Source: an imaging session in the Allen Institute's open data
# Volleys, bursts and twin synapses: the input and output of one neuron in mouse visual cortex

The tallest surges of excitation that reached this neuron rarely produced its strongest firing. While the mouse sat still, glutamate arrived across the dendrites in a rhythm of four to six beats a second. Now and then a beat grew into a giant volley, and more often than not the cell answered with one small event. Nearly all its big bursts came at other times, typically during a modest swell of input lasting a few hundred milliseconds.

Two synapses tracked the cell's firing better than any others imaged, though still loosely. They sat on opposite sides of the cell body, 155 µm apart, and received such similar messages that they may belong to one axon.

All of this comes from one cell in one mouse over 65 minutes. Measurements are from this session unless credited to other work, and the mechanisms are interpretations.

## The cell and the experiment

A pyramidal neuron in layer 2/3 of primary visual cortex collects thousands of excitatory synapses, mostly on dendritic spines. Its basal dendrites, which spread out around the cell body, hear largely from neighbouring cells and from layer 4, the main recipient of visual signals from the thalamus. Most recordings show what such a cell says. This one also shows part of what it hears.

The cell lay about 150 µm deep in the left visual cortex of a 16-week-old wild-type male mouse. Its depth and spiny dendrites suggest a layer 2/3 pyramidal neuron. It carried a green glutamate sensor, iGluSnFR4f, which reports transmitter arriving at individual synapses, and a red calcium sensor, RCaMP3, which reports firing indirectly. A two-photon microscope scanned the cell body and nearby dendrites in two planes, 15 µm apart, nearly 120 times a second.

The dendrites yielded 279 input sites, or about 240 once adjoining fragments with shared activity are counted together. "Input" below means the glutamate signal averaged over sites, each relative to its own mean. An "event" is an abrupt calcium rise in the cell body, probably one or a few spikes. Inhibition and membrane voltage were invisible, and no record of pupil size or gaze was available.

The mouse had no task and moved its running disc only 4% of the time. It saw drifting gratings in eight directions, 20 times each, with grey pauses between them. It also saw three clips from the film Touch of Evil, shuffled versions of those clips, and five minutes of zebra noise, a pattern of shifting black and white stripes. Each movie played five times. Input peaked 80 ms after a grating appeared, and responses to the noise lined up to within one movie frame across the hour, so stimulus timing is sound.

## 1. The input has a rhythm, and the screen changes its tempo

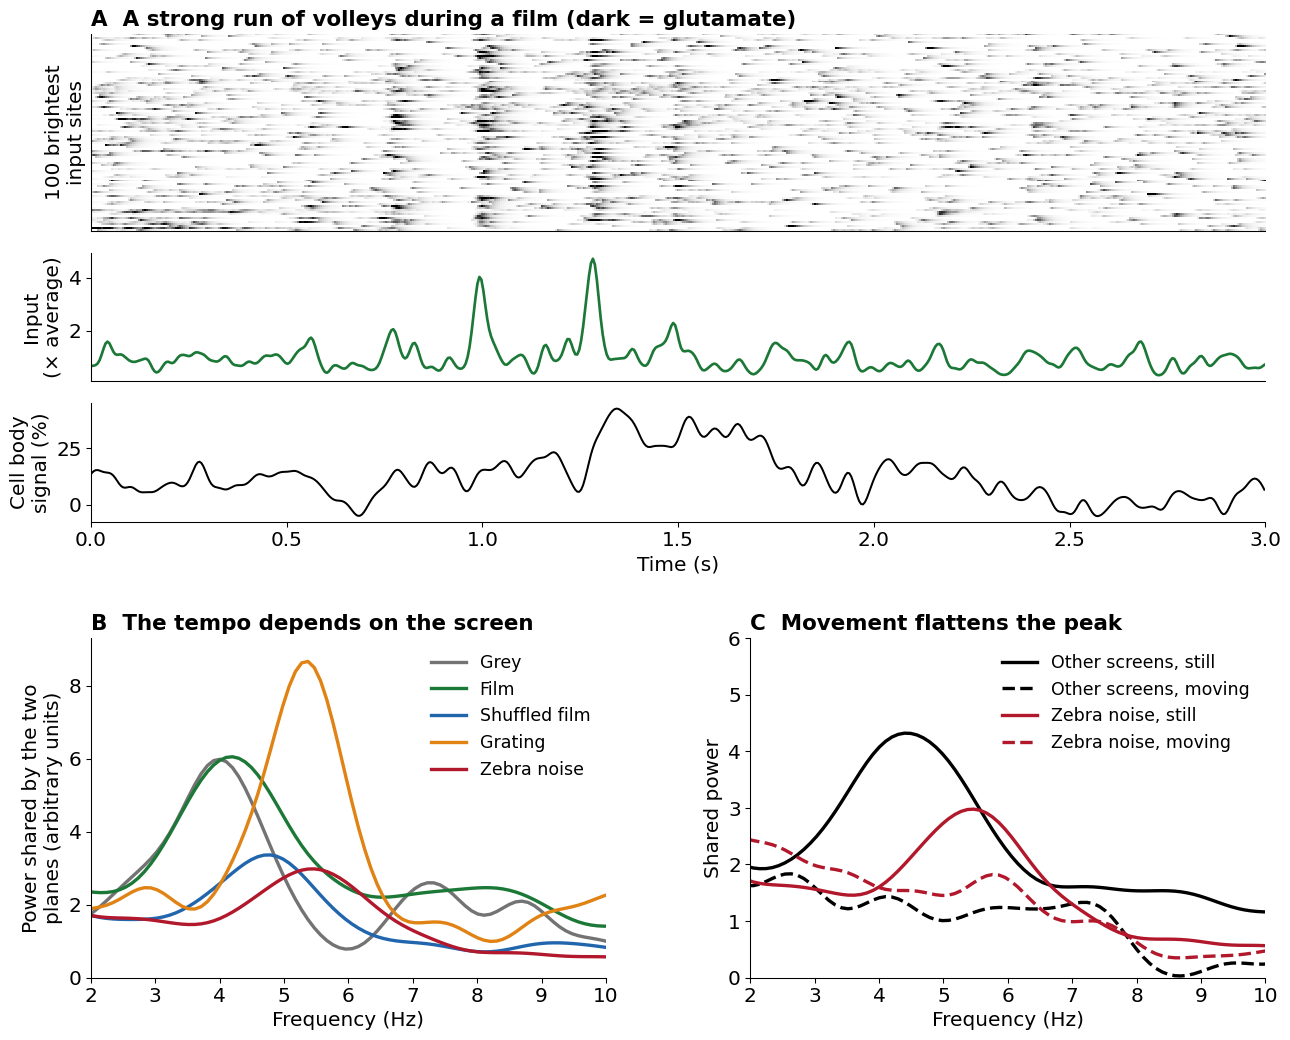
At rest, inputs all over the imaged dendrites waxed and waned together. The shared rhythm was weak at any one synapse but nearly universal: 258 of the 279 sites kept within an eighth of a cycle of the beat in the other plane. Panel A shows an unusually strong run.

The tempo depended on what the mouse saw (panel B). It was 4.0 Hz on a grey screen, 4.2 Hz during films, 4.8 Hz during shuffled films, 5.4 Hz during gratings and 5.5 Hz during zebra noise. These values recurred through the hour. Over five showings each, the longest film gave 3.9–4.4 Hz, its shuffled version 4.5–5.0 Hz and the noise 5.3–5.6 Hz.

The circuit was not echoing a flicker in the stimulus. Gratings drifted at 2 Hz, and in the three long movies at most 11% of the rhythm's power was locked to the frames. The rhythm was also present in the 11 seconds before the first stimulus. Sites that followed the crowd on grey did so during films too (correlation across sites 0.86, or 0.72 allowing for site brightness). Visual stimuli thus seem to change the pace of a pattern that the circuit already makes.

Breathing can shake the brain at similar frequencies and was not monitored. But shaking should brighten some spines while dimming others, and show in both colours. Here the sites rose together, and the dendrites' red signals shared no such peak.

Other work describes a 3–5 Hz rhythm in the visual cortex of awake mice. It reduces neurons' visual responsiveness (Einstein and colleagues, 2017) and has been tied to the loop between thalamus and cortex (Nestvogel and McCormick, 2022), although its origin is debated. This is probably the same rhythm, seen at the receiving synapses. One guess about the tempo is that stronger visual drive shortens the pause after each beat, so the next comes sooner.

## 2. The rhythm weakens when the mouse moves

Movement flattened the rhythmic peak, both during noise and during the other stimuli (panel C above). Across 21 bouts of movement, rhythmic power in the first nine seconds was 63% of that at matched resting times (p < 0.001). Input rose by 17% in the first second and then returned to near its resting level.

The change may start early. In the last second before a bout, rhythmic power was already halved (p = 0.009) and input was up 7%. The evidence is only suggestive, because several time windows were examined and the disc was often twitching by then.

The cell body fired more on average, at 2.4 times its matched resting rate over those nine seconds, but a few intense bouts supplied most of the excess. The median bout gave 1.3 times, and the cell exceeded its immediately preceding activity in only 9 of the 21.

The rhythm probably weakens because of the rise in arousal that accompanies movement, which is known to break up slow cortical synchrony. Nothing here requires a specific motor command.

## 3. Giant volleys evoke small events, while bursts ride on slow swells

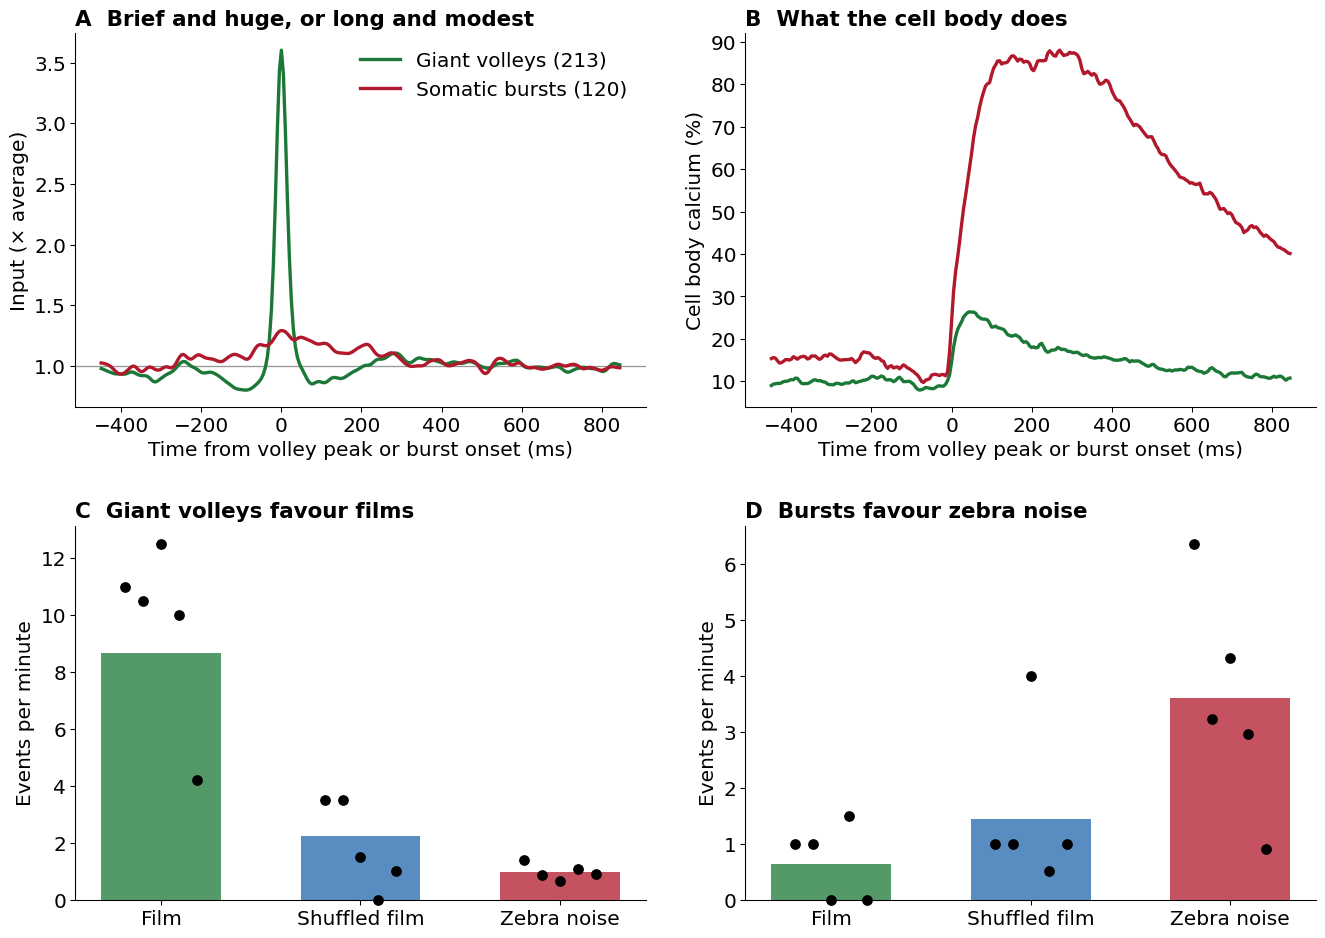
On 213 occasions, input briefly exceeded three times its average. Shifting the sites' records in time relative to one another left only three such peaks. These giant volleys lasted 15–20 ms at half height (smoothing widens them in panel A), and volleys picked out in one plane appeared at the same moment in the other. About 35% of sites were active in the 45 ms around a volley, against 19% at an ordinary moment, though some may have caught glutamate spilling from other cells' synapses.

The cell body noticed. An event accompanied 64% of giant volleys, compared with 5% of arbitrary windows of the same 70 ms length. But the response was small, with calcium fluorescence stepping up on average by 17% of its resting level.

The cell could do much more. At rest it produced 120 bursts, defined as calcium rises adding up to more than 80% within 300 ms. Only three began within 50 ms of a giant volley. Chance would give fewer than one, so volleys did not prevent bursts, but they accounted for very few.

Instead, input averaged about 9% above its mean in the 200 ms before a burst and 15% above as the burst developed (panels A and B). This swell ended while calcium was still high, which argues against red light leaking into the green signal. A swell alone was not enough. About one in six resting stretches of 300 ms carried as much input, and only about 5% of those came with a burst.

The two kinds of episode favoured different stimuli (panels C and D; dots are the five showings of the longest movie of each kind). Giant volleys came 8.7 times a minute during films, 2.2 during shuffled films and 1.0 during noise. Bursts ran the other way, at 0.6, 1.4 and 3.6 a minute. The opposition was not absolute, since gratings supported both a strong rhythm and 2.5 bursts a minute.

A volley probably recruits inhibitory neurons too, leaving the cell time for only a spike or two. On average, excitation itself also dipped just before and after a volley. A slow swell could hold the dendrites depolarised for long enough to engage NMDA receptors and sustain firing. Neither inhibition nor receptor currents were measured, and some of the swell could be the local network's response to the same activity that made the cell burst.

## 4. Two distant synapses share a message, and it best predicts the cell's firing

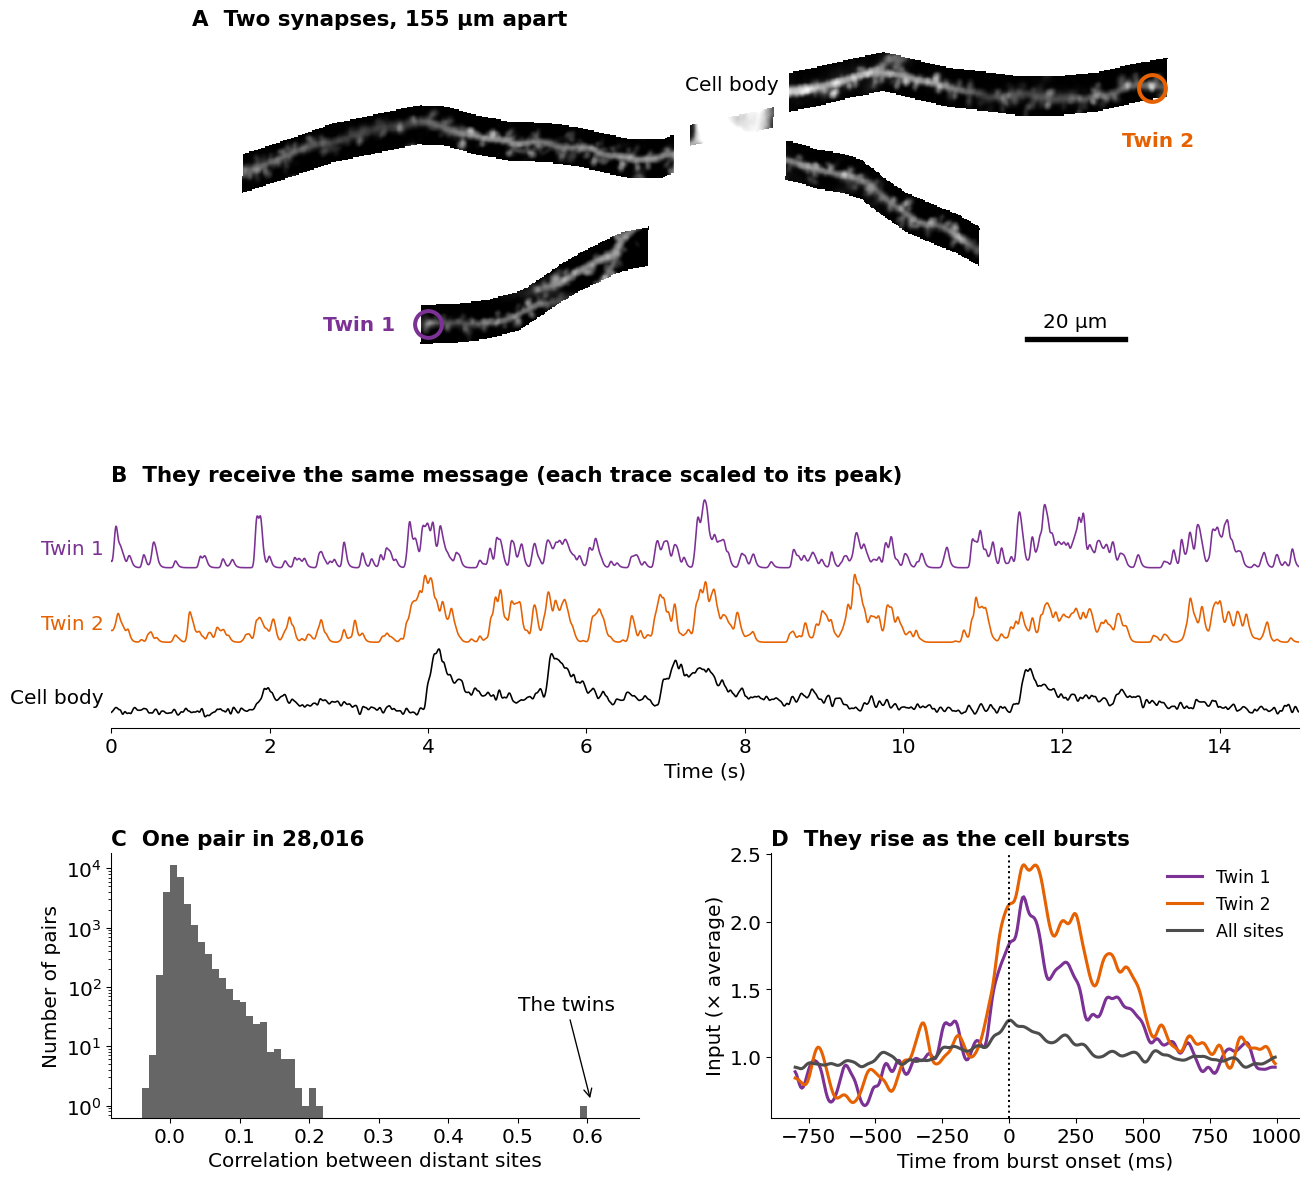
Distant synapses were mostly close to independent. Among 28,016 pairs that were more than 5 µm apart or in different planes, the median correlation over tenths of a second was 0.009. The second highest was 0.21. The highest was 0.60 (panel C).

These twins were bright, spine-like swellings on different dendrites, 74 and 86 µm from the cell body in a straight line. They received glutamate in matching trains, often lasting several hundred milliseconds (panel B), and preferred the same grating direction. Most of the match lay in these slow trains, although the twins also coincided unusually often within a few tens of milliseconds.

Shared visual tuning cannot explain the match, because their correlation was still 0.52 on a grey screen. Nor were they reporting the cell's own spikes: it was 0.56 during the 31 minutes in which no event was detected nearby in time. Both lay near the ends of the scanned strips, but local image movement is unlikely too. Sites only 1–5 µm from one twin correlated with the other twin at 0.06 or less.

The twins also ranked first and second of all 240 sites in their correlation with the cell's output, and did so in each half of the session separately. Their values were 0.16 and 0.14, against 0.10 for the next site and a median of 0.02. On average their input began to climb about 100 ms before a burst and doubled during it (panel D), though it was below its mean in about a third of bursts. In the 5% of moments when they were most active, the cell's output was 4.3 times that at other times. Even so, the cell stayed silent in 81% of those moments, and it did not detectably share their direction preference.

The simplest reading is that one presynaptic neuron contacts this cell on two branches. Two very tightly coupled neurons would look similar, and only anatomy could decide. In mouse visual cortex, the strongest connections are known to link cells with similar responses (Cossell and colleagues, 2015). The twins may be such a connection at work, coming from a partner that belongs to the same active group of neurons. Their brightness makes them easier to measure, which helps their rank, and correlation does not show that they cause the firing.

Being close together, by contrast, gave synapses little in common. In the cell body's plane, the mean correlation was 0.012 for sites 2–5 µm apart and also 0.012 for sites more than 50 µm apart. The deeper plane showed a slight advantage for neighbours, 0.036 against 0.029 (p = 0.03). Neighbours were not detectably more alike in their responses to zebra noise. Sites closer than 2 µm were more alike, but they may be parts of one synapse. Among the synapses sampled, clustering beyond that distance was weak at most.

## 5. The inputs follow noise far better than films

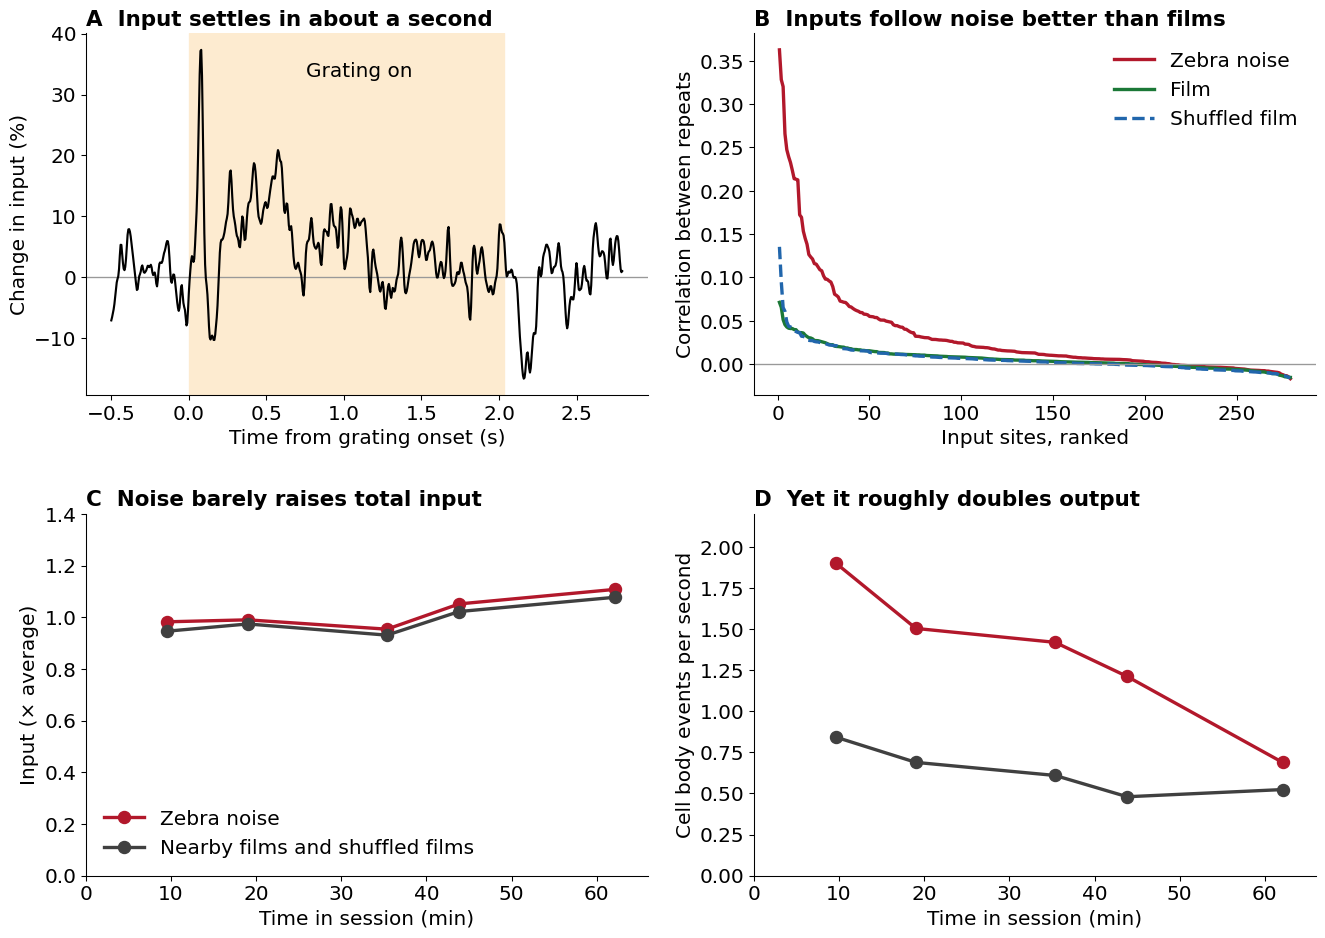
Gratings changed total input mainly in their first second (panel A). Input rose by 37% at 80 ms, dipped, and averaged 10% above baseline between a quarter and three quarters of a second. During the last second it was only 2% above baseline. The brightest quarter of sites, where measurement noise dilutes the signal least, peaked at 65% and settled at 6%. When the grating vanished, input fell 15% below baseline. Under this nearly steady total, 60 sites significantly increased their activity and 21 decreased it. Fast inhibition and adaptation in the upstream circuit probably keep the sum in check.

Fifty-four sites (19%) distinguished grating directions, mostly weakly, and half of those favoured the same one of the four orientations. The cell body showed neither a significant grating response (p = 0.70) nor tuning (p = 0.30). Only one stripe width and speed was tried, so these gratings may simply have missed its preferences.

Zebra noise was the stimulus that the inputs followed best (panel B). Over equal durations, 123 sites (44%) repeated their pattern of activity from one showing to the next more than chance allows. Only 34 did so for films and 33 for shuffled films. The best site's correlation between repeats was 0.36 for noise and 0.07 for films. The cell body repeated itself weakly during noise (about 0.05) and shuffled films (0.04), and not detectably during intact films.

These fractions depend on how well a site can be seen. Over the whole noise movie, 86% of the brightest quarter of sites were reliable, against 14% of the dimmest quarter.

Sharp, high-contrast edges probably drive the upstream cells more consistently than these films did. The films were also displayed at a different scale, so this is no general verdict on natural scenes. Giant volleys did not mask the responses to films: with the second around each volley left out, the best site still reached only 0.09.

## 6. Noise doubles the output with little extra measured glutamate

With the mouse still, the cell produced 1.35 events a second during zebra noise, 0.67 during either kind of film and 0.83 on grey. Compared with films shown nearby in time, noise raised the event rate 2.2- to 2.5-fold in the first four showings and 1.3-fold in the last. Total input rose by only 2–4% (panels C and D above).

Measurement noise at dim sites dilutes that percentage, but the contrast survives stricter measures. The brightest quarter of sites gained 3–9%, and their largest glutamate signals became 2–17% more frequent. A steady rise in background glutamate is harder to exclude, because the cell body's green fluorescence dimmed by 4% during every showing of the noise, perhaps as blood flow rose.

Which synapses were active mattered somewhat. A weighted sum of the sites predicted the cell's output in held-out stretches with a correlation of 0.30, against 0.21 for the plain average. The best 20 sites alone reached 0.26. Yet weights learned from the other stimuli accounted for only about a fifth of the extra activity during noise.

The spike threshold may supply part of the remainder, because output rose steeply at the upper end of the input range. Reduced inhibition, or excitation on the unobserved apical dendrites, could supply more. Arousal is a real alternative as well. Thirteen of the 21 movement bouts began during noise, which filled 39% of the session, and a motionless mouse can still be more alert.

## 7. Over the hour, the input holds while the measured output fades

From the first showing of the noise to the last, the cell's event rate fell from 1.9 to 0.7 a second. Its synapses showed no matching fatigue. Their relative glutamate signal rose by 13%, and their visual messages stayed the same. Among the 66 most reliable sites, responses to the first and last showings, 52 minutes apart, correlated at 0.10, compared with 0.11 for the first two showings.

The cell may have become less excitable, but the sensor is an equally good suspect. Resting red fluorescence fell by 37%. Between the first and last thirds of the session, the calcium step after a giant volley shrank by about 60%, and the share of volleys with a detectable event fell from about four fifths to half. Bleaching or stress from the light could hide small events. The stability of the inputs' visual responses is the firm result, and the decline in output should not be read as habituation.

## What this cell suggests

The glutamate signal on these dendrites, averaged over seconds, changed little with what was on the screen. Its timing and its distribution among synapses changed more. The cell marked brief, widespread volleys with small events, and it tended to burst during longer swells in which a particular pair of synapses often stood out.

A reasonable guess is that the volleys report the state of the wider network, while bursts report that the cell's own close partners have become active. Recording voltage alongside glutamate, and tracing the twins back to their source, would test that idea.

